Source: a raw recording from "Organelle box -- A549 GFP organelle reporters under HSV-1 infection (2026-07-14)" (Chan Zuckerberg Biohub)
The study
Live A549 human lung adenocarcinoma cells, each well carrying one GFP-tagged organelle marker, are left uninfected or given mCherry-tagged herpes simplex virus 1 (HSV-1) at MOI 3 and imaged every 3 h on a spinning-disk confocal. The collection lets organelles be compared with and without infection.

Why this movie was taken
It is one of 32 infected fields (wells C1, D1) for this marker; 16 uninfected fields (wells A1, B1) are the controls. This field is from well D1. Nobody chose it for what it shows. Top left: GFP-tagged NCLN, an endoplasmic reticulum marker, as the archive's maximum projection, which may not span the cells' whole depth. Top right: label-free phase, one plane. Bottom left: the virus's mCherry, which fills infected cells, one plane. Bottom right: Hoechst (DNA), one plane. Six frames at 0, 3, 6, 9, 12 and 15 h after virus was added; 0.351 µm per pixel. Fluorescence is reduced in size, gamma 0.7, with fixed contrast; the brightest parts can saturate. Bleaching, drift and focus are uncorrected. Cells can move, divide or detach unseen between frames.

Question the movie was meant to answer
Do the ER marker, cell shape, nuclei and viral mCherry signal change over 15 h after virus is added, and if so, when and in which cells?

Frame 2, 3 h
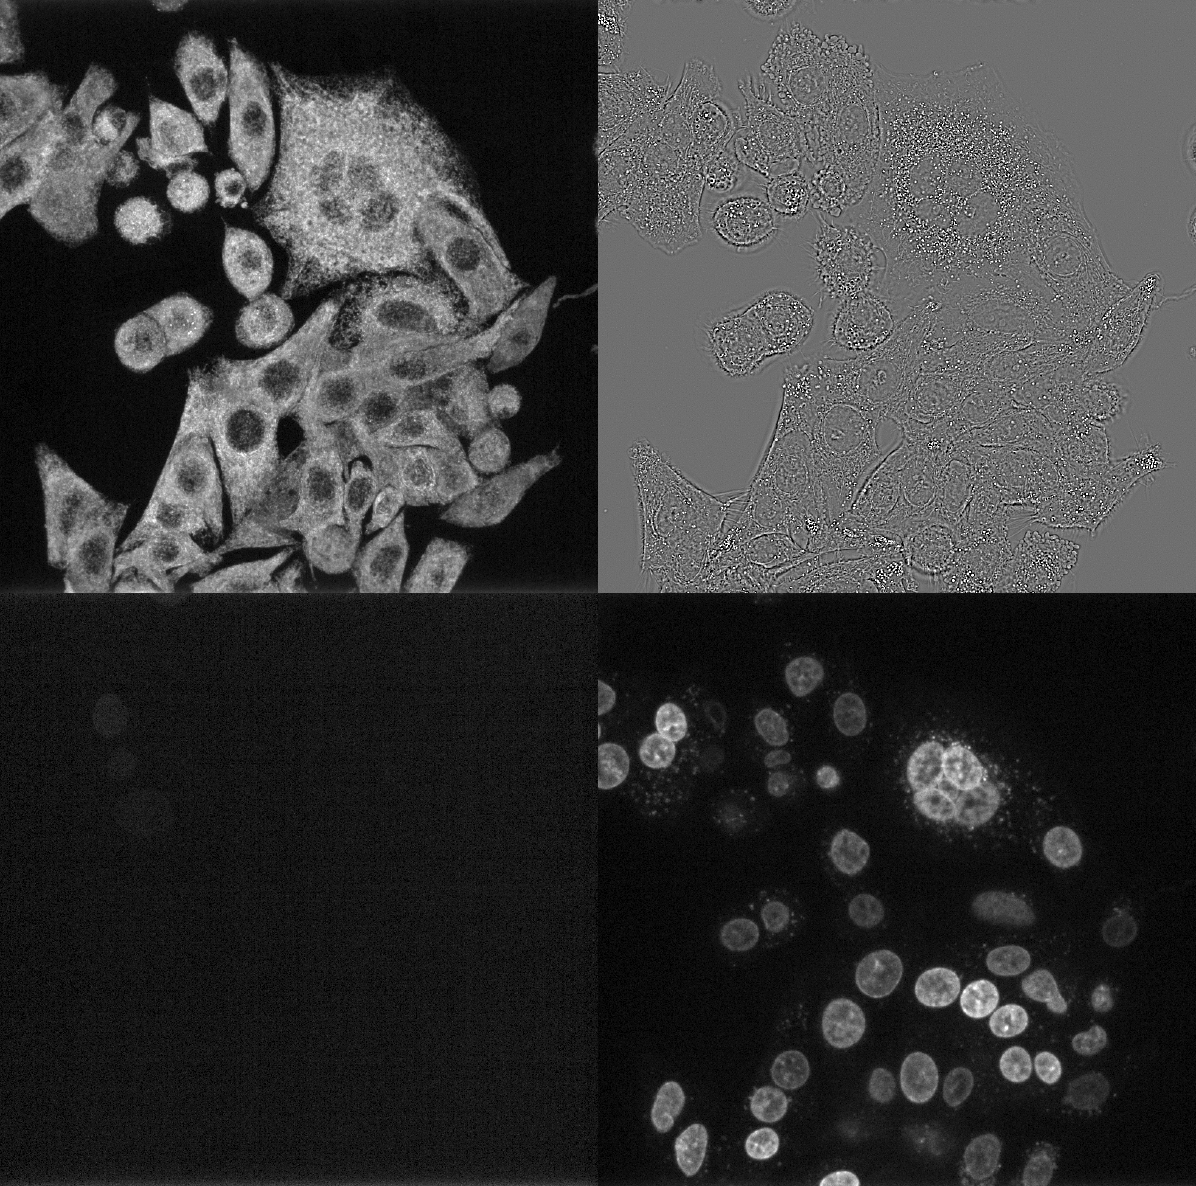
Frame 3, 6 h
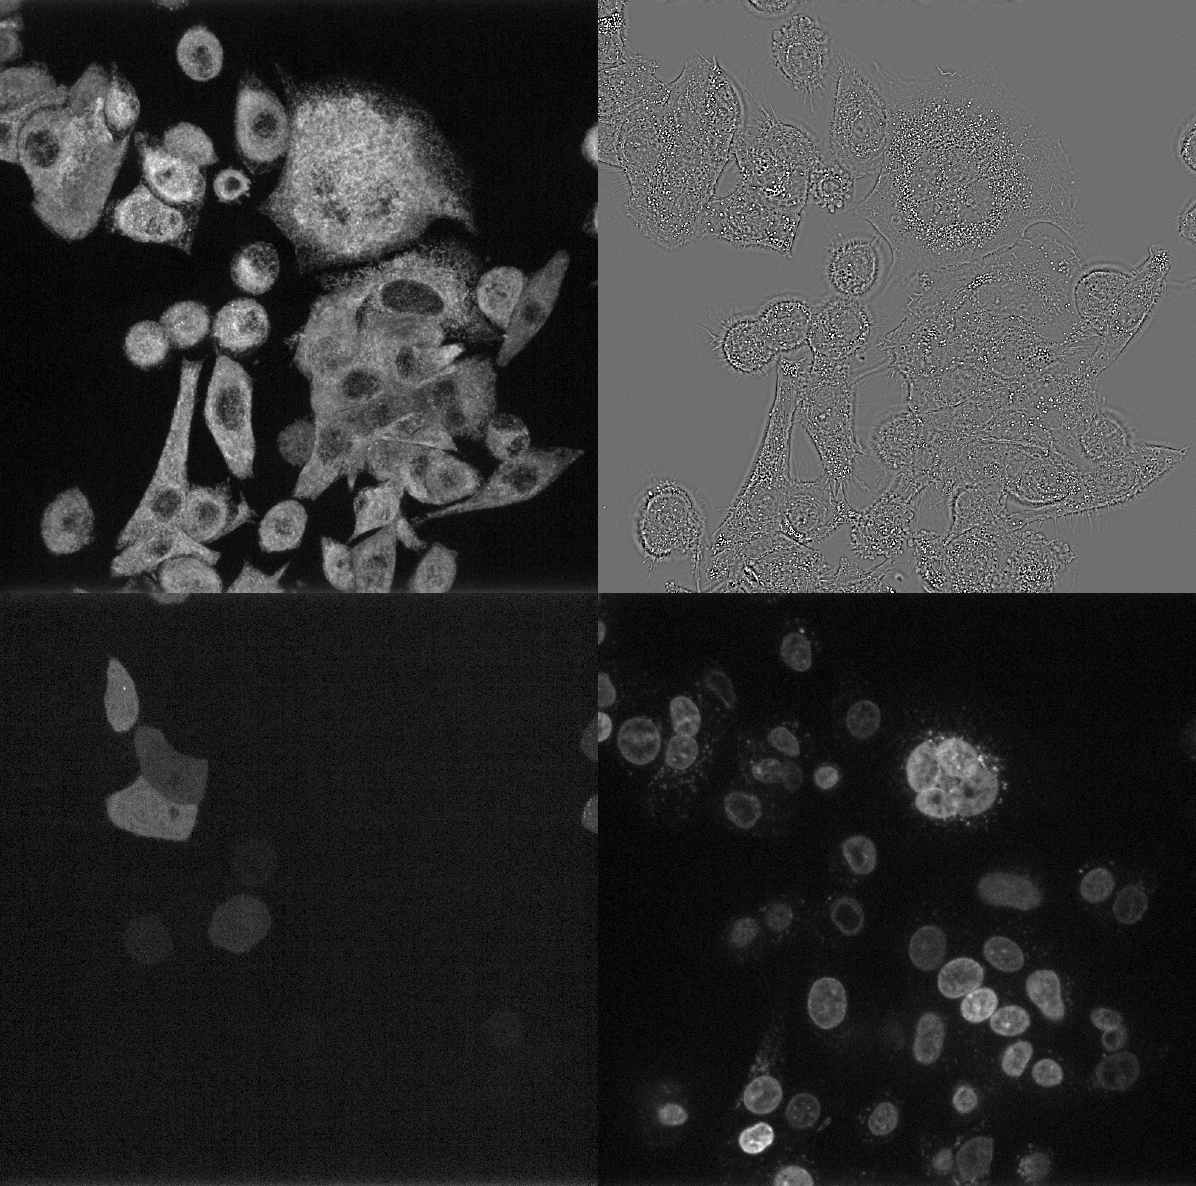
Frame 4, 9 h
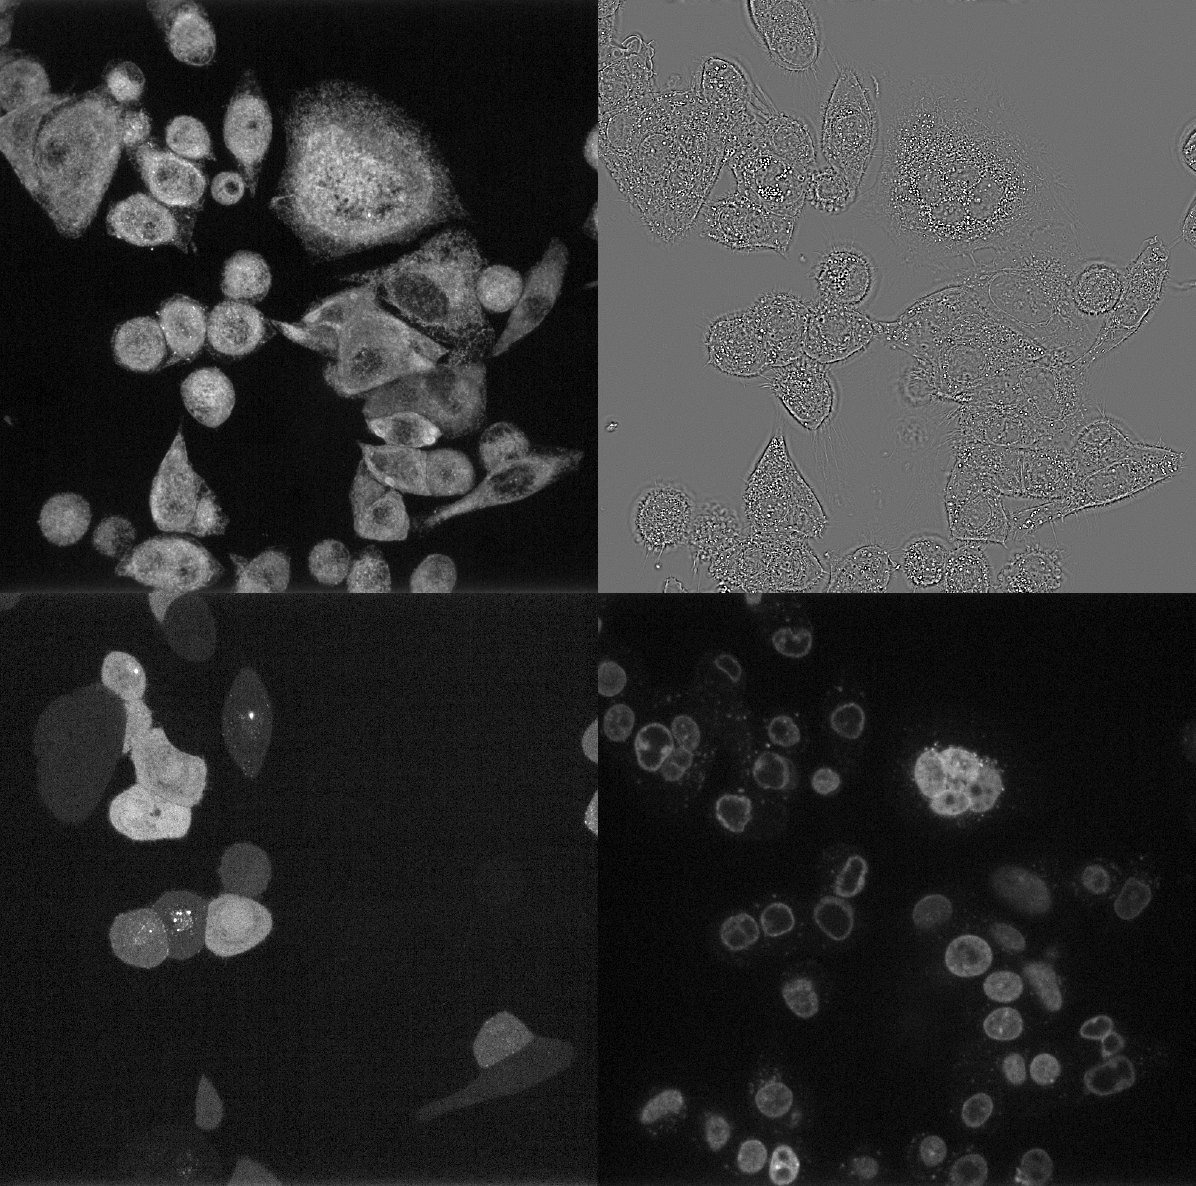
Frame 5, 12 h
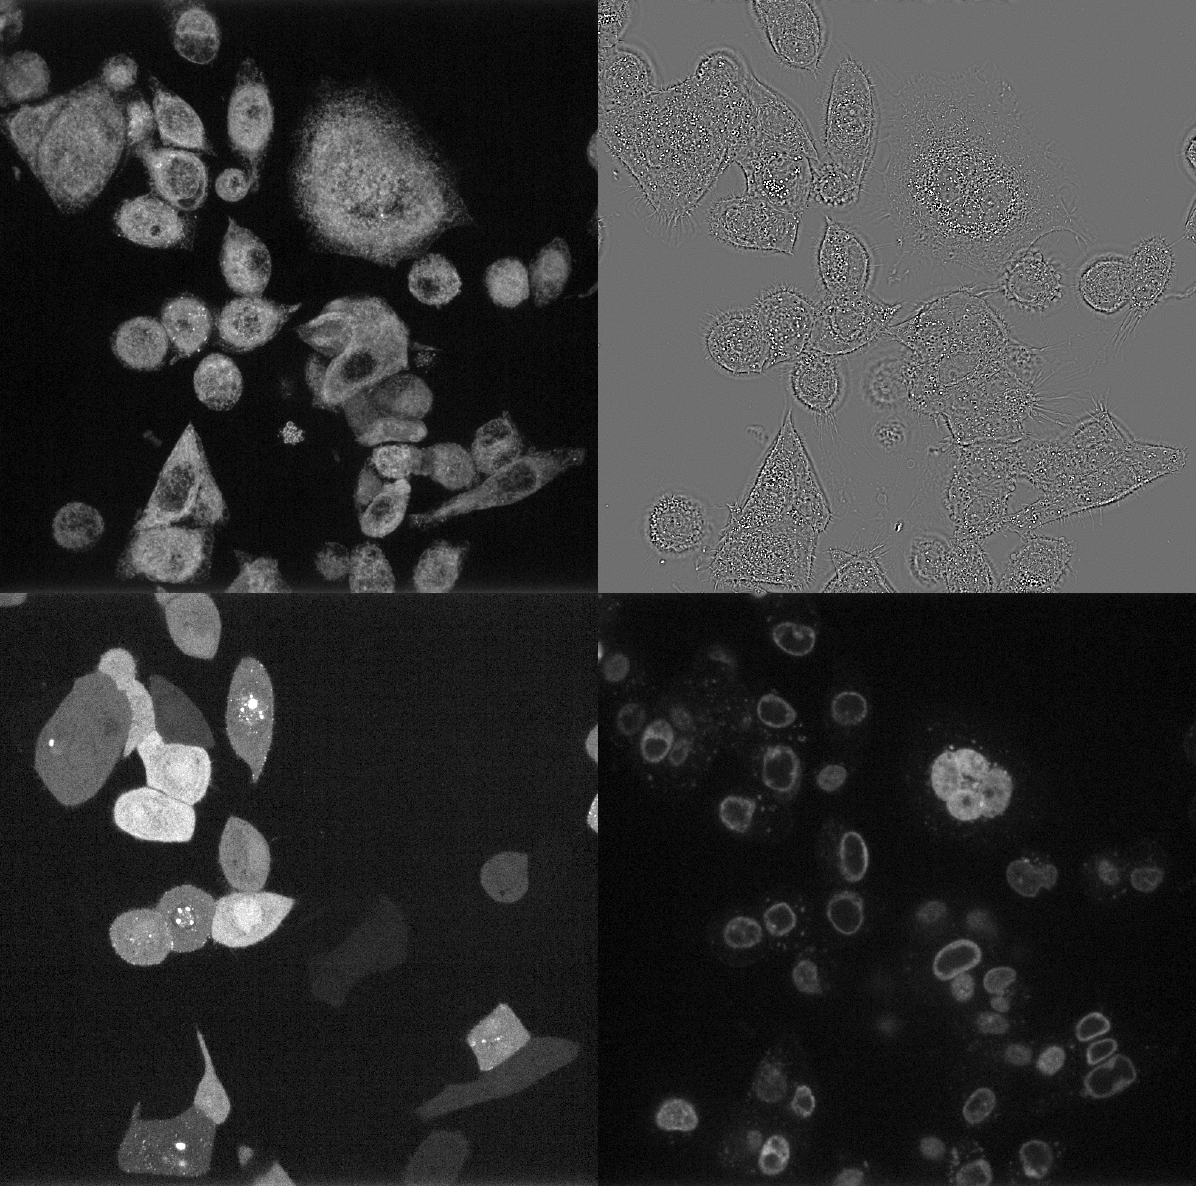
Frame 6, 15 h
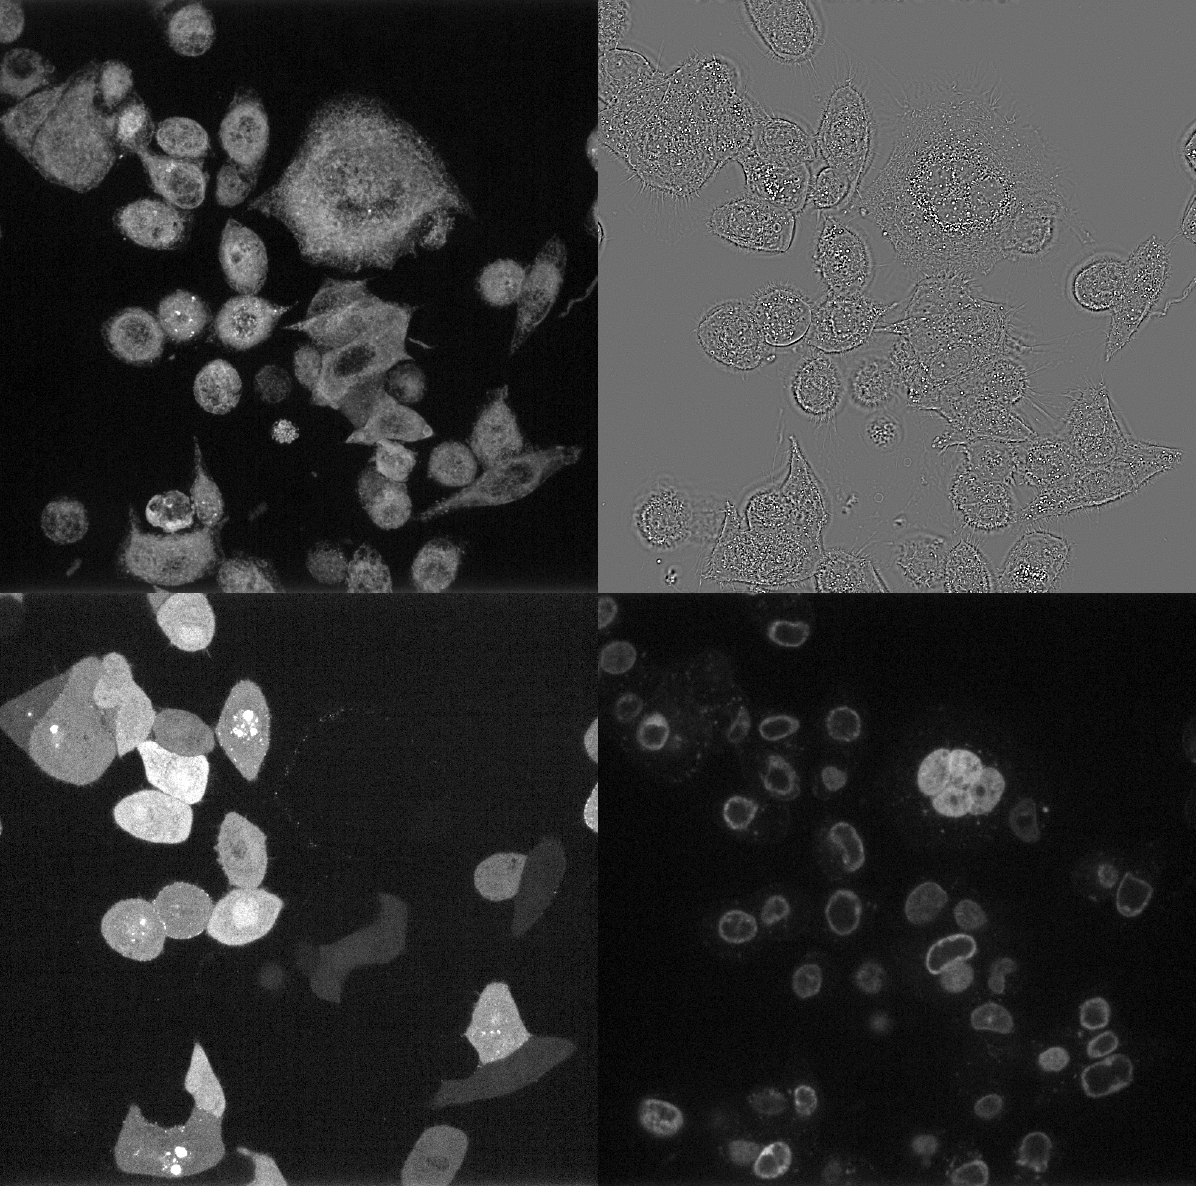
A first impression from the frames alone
Cells contract early and across the field, before or without reporter, and sometimes reversibly. Frames: gaps open and many cells round or narrow by 3 h, when only three cells show faint mCherry; some, including early positive cells, later respread. Cover falls while the uninfected fields compared in the notes spread. Known: HSV-1 rounding is usually tied to late gene expression, so this is early. Inference: candidates are receptor engagement or entry signalling to actin and adhesion, incoming tegument proteins, a soluble signal, or a component of the virus stock. Contraction in cells still negative at 15 h is what infection-driven rounding explains least easily.

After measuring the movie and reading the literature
Cells often shrink before the virus reporter shows
In three fields of herpes-infected lung cells, 28 of 44 tracked cells that turned red had already shrunk at least one frame (3 h) earlier, so many cells that contract while looking uninfected had simply not lit up yet, although a few never did.

What would settle the cause is not here: there is no inactivated virus, no stock-matched mock, no immediate-early marker and no frame between 0 and 3 h. What follows is timing, not mechanism.

The contraction is real. In the main field GFP cover falls from 0.59 to 0.36 over 15 h with nuclei steady near 40. Cover falls in 3 of 3 infected movies (2 wells) and in 0 of 3 uninfected movies (2 wells), which spread. It begins by 3 h, when few cells are red, but most of it comes between 3 and 6 h.

The first reader read this as field-wide. Following 55 interior cells shows an order. Cells that turn red at 6 or 9 h are at about 0.6 of their starting area by 6 h; those turning red at 12 h (n=7) shrink at 9 h, and at 15 h (n=4) at 12 h. Of 44 positive cells, 28 shrank at least one frame before red, 6 in the same frame, 3 later and 7 never by this cut-off. The shrinking step 3 h before onset exceeds shuffled onsets at low red thresholds, but at higher thresholds it moves to 6 h before, so the lead is partly a matter of detection. Image strips show round, not-yet-red cells that are red in the next frame.

Several results cut the other way. The 11 never-positive cells also end smaller than controls (0.80 against 1.05), a giant multinucleate cell retracts without turning red, and among still-negative cells the order is significant only at 6 h. A neighbour effect, abortive infection or shared signal may act on these. Re-spreading is clear in one cell but not as a population effect.

Could the display produce it? GFP is a maximum projection of an ER marker, and dimming can shave thin edges; ER drawn in from the edge would look like contraction. The adaptive threshold and round outlines in phase argue against this for the main effect, though the phase-texture measure falls only slightly. mCherry is one plane, and rounding may itself make it easier to see, which could sharpen the order. Areas come from a nucleus-seeded partition, noisy where cells crowd.

HSV-1 rounding is established knowledge. The nearest study opened places it at late gC onset; others link small round cells to higher viral expression and show altered neighbours, or read reporter-negative cells as abortive infections. What is left as new is a 3-6 h lead over a reporter of unknown kinetics, in 28 of 44 cells, most simply explained by reporter delay.

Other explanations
1. Field-wide soluble signal, neighbour effect or stock component. For: never-positive cells also shrink (0.80 against 1.05 at 15 h); cover falls by 3 h; the mock inoculum is undocumented. Against: groups with onset at 12-15 h keep full median area to 6-9 h in the same medium. About 12% as main cause; a contribution to the negative cells is quite possible.
2. Receptor engagement, entry signalling or incoming tegument instead of new viral gene expression. Asynchronous entry followed by a fixed lag gives the same order, so this is a version of the best explanation that the movie cannot separate.
3. Position or state: edge or loosely attached cells round more easily and are infected earlier. Not tested by stratifying on position. It does not explain the controls, which include edge cells and spread. About 13%.
4. Measurement. Single-plane mCherry may become easier to detect once a cell has rounded into the plane, which could create part of the order; cells already round yet not red until the next frame argue that this is not all of it. GFP projection and partition errors are covered in the full report. About 10% for the order; about 2% for the contraction itself.
5. Contracted never-positive cells: abortive or late infection, dying cells, pulling by neighbours; not separable here.

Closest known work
Nearest opened: PMC7948757 (passages). HSV-1 with eYFP-ICP0 (immediate early) and gC-mCherry (late): cells usually start to round in stage 3, when gC appears, and are rounded in stage 4. Same: rounding staged by fluorescent reporters in live cells. Differs: fibroblasts, and rounding placed at late-gene onset, not before a reporter. Left as new: per-cell contraction one or two frames before detectable mCherry in A549, which a slow or late reporter could explain without new biology.
PMC10374626 (opened, passages): multiplexed single-cell HSV-1 states, mostly HeLa; a subpopulation with higher viral expression is smaller and rounder, and uninfected neighbours change state. Differs: not the same cells followed in time. The neighbour result is relevant to the never-positive cells here.
PMC6570482 (opened, passages): live ICP4-YFP in fibroblasts; onset mostly 1-4 h with later peaks; ICP4-negative cells read as abortively infected. The passages read do not report rounding.
PMC2882321 (opened, searched for rounding words, no match): ICP0 dismantles microtubules (title); candidate mechanism only.
PMC5850386 (opened, passages): review; pUS3 stress-fibre loss in other alphaherpesviruses, gD-nectin signalling to actin; candidates only.
PMC5686157 (not opened; abstract): mouse cytomegalovirus M25 and cell rounding; another virus.

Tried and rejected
Fixed-threshold cover at the 3 h frames of B_1_4 and B_1_2: frames unevenly dim. Recovery score (below 0.75, then a 1.25-fold rise): 22/36 contracted infected cells against 7/8 contracted control cells, so it reports measurement noise and does not support reversibility. Hoechst ring index: undefined in some frames, not used. Within-field rho of onset with area: 0.35 at 3 h (p=0.009), 0.34 at 6 h (p=0.016), but 0.24 at 9 h (p=0.085) and 0 at 12 and 15 h. Phase-texture fraction: insensitive, since halos fill gaps, and only weakly supportive. Known classification errors left in: a small round cell in main (x227 y181) given onset 9 h, and probably one in main (x165 y506) given onset 15 h, look negative and take red from neighbours; some crowded tracks swap cells (area ratio up to 2.32 in D_1_4). Not done: stratifying by island edge, hand outlines, a chance baseline for the 28 of 44 count.

